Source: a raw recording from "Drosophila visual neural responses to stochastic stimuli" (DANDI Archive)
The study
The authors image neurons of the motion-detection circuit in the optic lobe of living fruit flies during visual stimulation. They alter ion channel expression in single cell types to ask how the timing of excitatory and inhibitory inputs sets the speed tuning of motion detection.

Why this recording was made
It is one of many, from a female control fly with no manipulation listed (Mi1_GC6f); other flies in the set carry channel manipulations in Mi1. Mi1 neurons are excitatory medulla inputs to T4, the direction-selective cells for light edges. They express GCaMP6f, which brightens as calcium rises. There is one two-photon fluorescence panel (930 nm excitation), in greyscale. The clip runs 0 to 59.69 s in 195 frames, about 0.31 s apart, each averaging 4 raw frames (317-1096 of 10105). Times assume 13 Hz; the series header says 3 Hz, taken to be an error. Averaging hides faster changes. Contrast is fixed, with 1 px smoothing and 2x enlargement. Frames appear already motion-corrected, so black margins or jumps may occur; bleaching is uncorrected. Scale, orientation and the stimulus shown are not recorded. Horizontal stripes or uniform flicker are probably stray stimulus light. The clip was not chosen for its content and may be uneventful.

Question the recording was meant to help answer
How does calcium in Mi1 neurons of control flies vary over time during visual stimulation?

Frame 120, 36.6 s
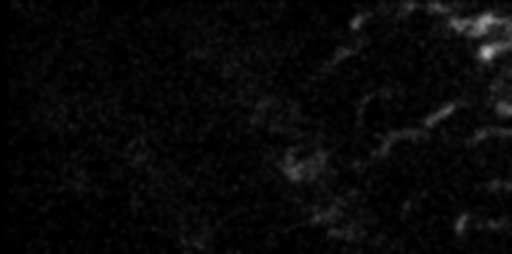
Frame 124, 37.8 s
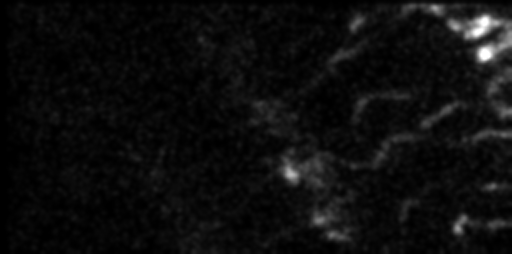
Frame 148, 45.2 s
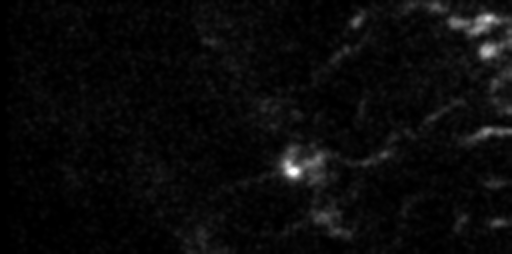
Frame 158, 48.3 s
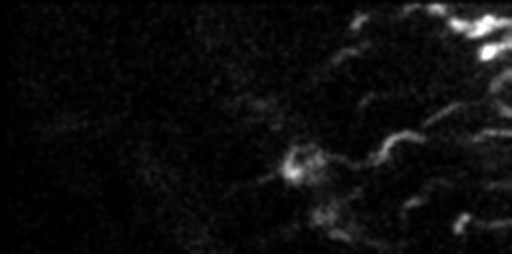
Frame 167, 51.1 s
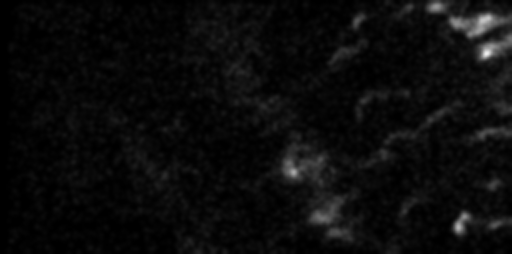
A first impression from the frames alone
One Mi1 probably shows a whole-cell calcium rise reaching its deep terminal. Seen: by 45.8 s the axon runs unbroken into the brightest ring of the clip, a fibre leaves the opposite side, and a patch appears in the deeper band. My notes record that all fall to about half or less within about a second, while neighbouring arbors change little and the brain hardly moves sideways. Inference: depolarization probably spread along one Mi1 to the layer where it drives T4. Refocusing would have to sharpen three separate depths of one column and spare its neighbours. The fibre is seen only in pieces, so identity with the patch is not proven.

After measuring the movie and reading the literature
Two neighbouring fly neurons probably brighten together, reaching terminals
In one brief event, a fly motion-pathway neuron and a fainter neighbour appear to have brightened together, and the deep bright patch that looked like one cell's ending is better explained as the overlapping endings of both.

Mi1 neurons carry light-increment signals down to the medulla layer where T4 cells compute motion direction. The first reader saw one Mi1 light up from axon to deep terminal. This rests on one event in one fly, with no stimulus log, structural marker or raw 13 Hz data, so cause, cell identity and onset order stay untested.

The brightening is real. At frame 150 the ring, near axon and deep patch reach their clip maxima (dF/F 2.0, 1.75, 2.6), while most other structures stay in range. One other axon segment also rose moderately (z 2.1), and image similarity dipped slightly, so a small depth shift is not excluded.

The ring is linked to part of the patch. With the event excluded, a ring-seeded map draws near axon, fibre and upper-right patch, beyond every shifted control. A sister movie of this fly shows such pairing for 2 of 3 arbors; four movies of other flies did not.

But one cell explains the patch poorly. Of three strong ring episodes, the patch follows two; at frame 19 the ring was 112 and the patch 17. A faint arbor just below the ring jumps almost fivefold in the event. Outside it, this arbor tracks the lower-left patch even after ring, shared signal, backgrounds and lower neighbour are removed (r 0.56), whereas the ring hardly does (0.18). Of 780 placebo boxes, the eight best all fall on this arbor, and it raises cross-validated fit from 0.40 to 0.63, against 0.52 for local background.

Evidence against this reading: it predicts 34.5 at frame 150 where 47.5 is seen. The ring's own part of the patch is also above prediction, local background brightens too, and patch decay is faster than axon decay. A steeper terminal response could fill the gap, as could regression on a faint, noisy signal.

Processing matters. Averaging four frames hides order and any faster peaks; display clipping understates the ring, not the near axon or patch. A single optical plane lets two endings look like one. These could distort sizes, but averaging, registration or excerpting would not create a rise confined to two linked paths. Choosing this minute cannot say how common such events are.

The ring-linked process ends near x=400, and no soma or outer arbor joined, so 'whole-cell' is unproven. The best reading is an ordinary local response in two adjacent Mi1 columns, visual drive being inferred. Mi1 terminal calcium at light onset is published (PMC13211874); the source paper could not be opened. What is left is a single-trial example, and a caution that one patch can be two endings.

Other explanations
1. One Mi1 only (first reader): about 10%. For: ring, fibre and part of the patch covary. Against: ring episode 18-20 without the patch, and the faint arbor's specific link to the lower-left patch.
2. Supralinear or variable terminal calcium as the main cause: about 6%. For: 34.5 predicted v 47.5 seen; upper-right part 15-17 at frames 18-20 but 27 at frame 150; patch falls faster than axon and fibre. Against: a noisy faint predictor understates its slope.
3. Out-of-focus glow or neuropil common to the lower image: about 4%. For: local background correlates 0.30 with the lower-left patch, and the faint-arbor map is broadly positive low in the image. Against: removing it leaves 0.56.
4. Depth motion: about 4%. For: no marker; pattern similarity 0.77-0.82 at 149-151, below the 0.85 median, one frame below the 5th percentile of 0.79. Against: graded time course, and most neighbours in the same bands stay in range.
5. Stray light or display: about 1%. Background z -0.3 and 0.3 at frame 150.

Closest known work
Nearest: PMC13211874 (passages opened): in vivo GCaMP6f in Mi1 axon terminals, transient then plateau at light onset. Same: cell type, sensor, terminal calcium. Differs: manually chosen terminal ROIs averaged over cells; the passages read do not follow arbor to terminal or separate abutting columns. Left as new: only a single-trial example of arbor-to-terminal tracing by correlation, and the overlap caution.
PMC6079023 (passages opened): Mi1 calcium pooled over layers 8-10 ex vivo under L1 activation; cites earlier in vivo M10 GCaMP6f. Differs: optogenetic inhibition, no compartment comparison.
PMC13643278 (passages opened): channel placement in T4/T5; bears only on the nonlinear rival.
PMC5435463 (not opened; abstract only): T4 input connectome.

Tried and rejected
- Whole axon as one cell: rejected; far segments flat.
- Visible lower neighbour as patch source: rejected; residual r 0.01, prediction 20.0 v 21.4 without it.
- Onset order: lags peak at 0, not resolvable at 0.31 s.
- Patch as a scaled copy of its usual ring-linked shape: spatial r 0.68, centroid about 6 px lower.
- Background as the reason for the second-arbor link: tested, reduces r from 0.61 to 0.56 and the arbor's link to the upper-right patch from 0.36 to 0.20.
- Second-fly replication: tried in 4 movies, not obtained.
- One run failed on a syntax error and was repeated.

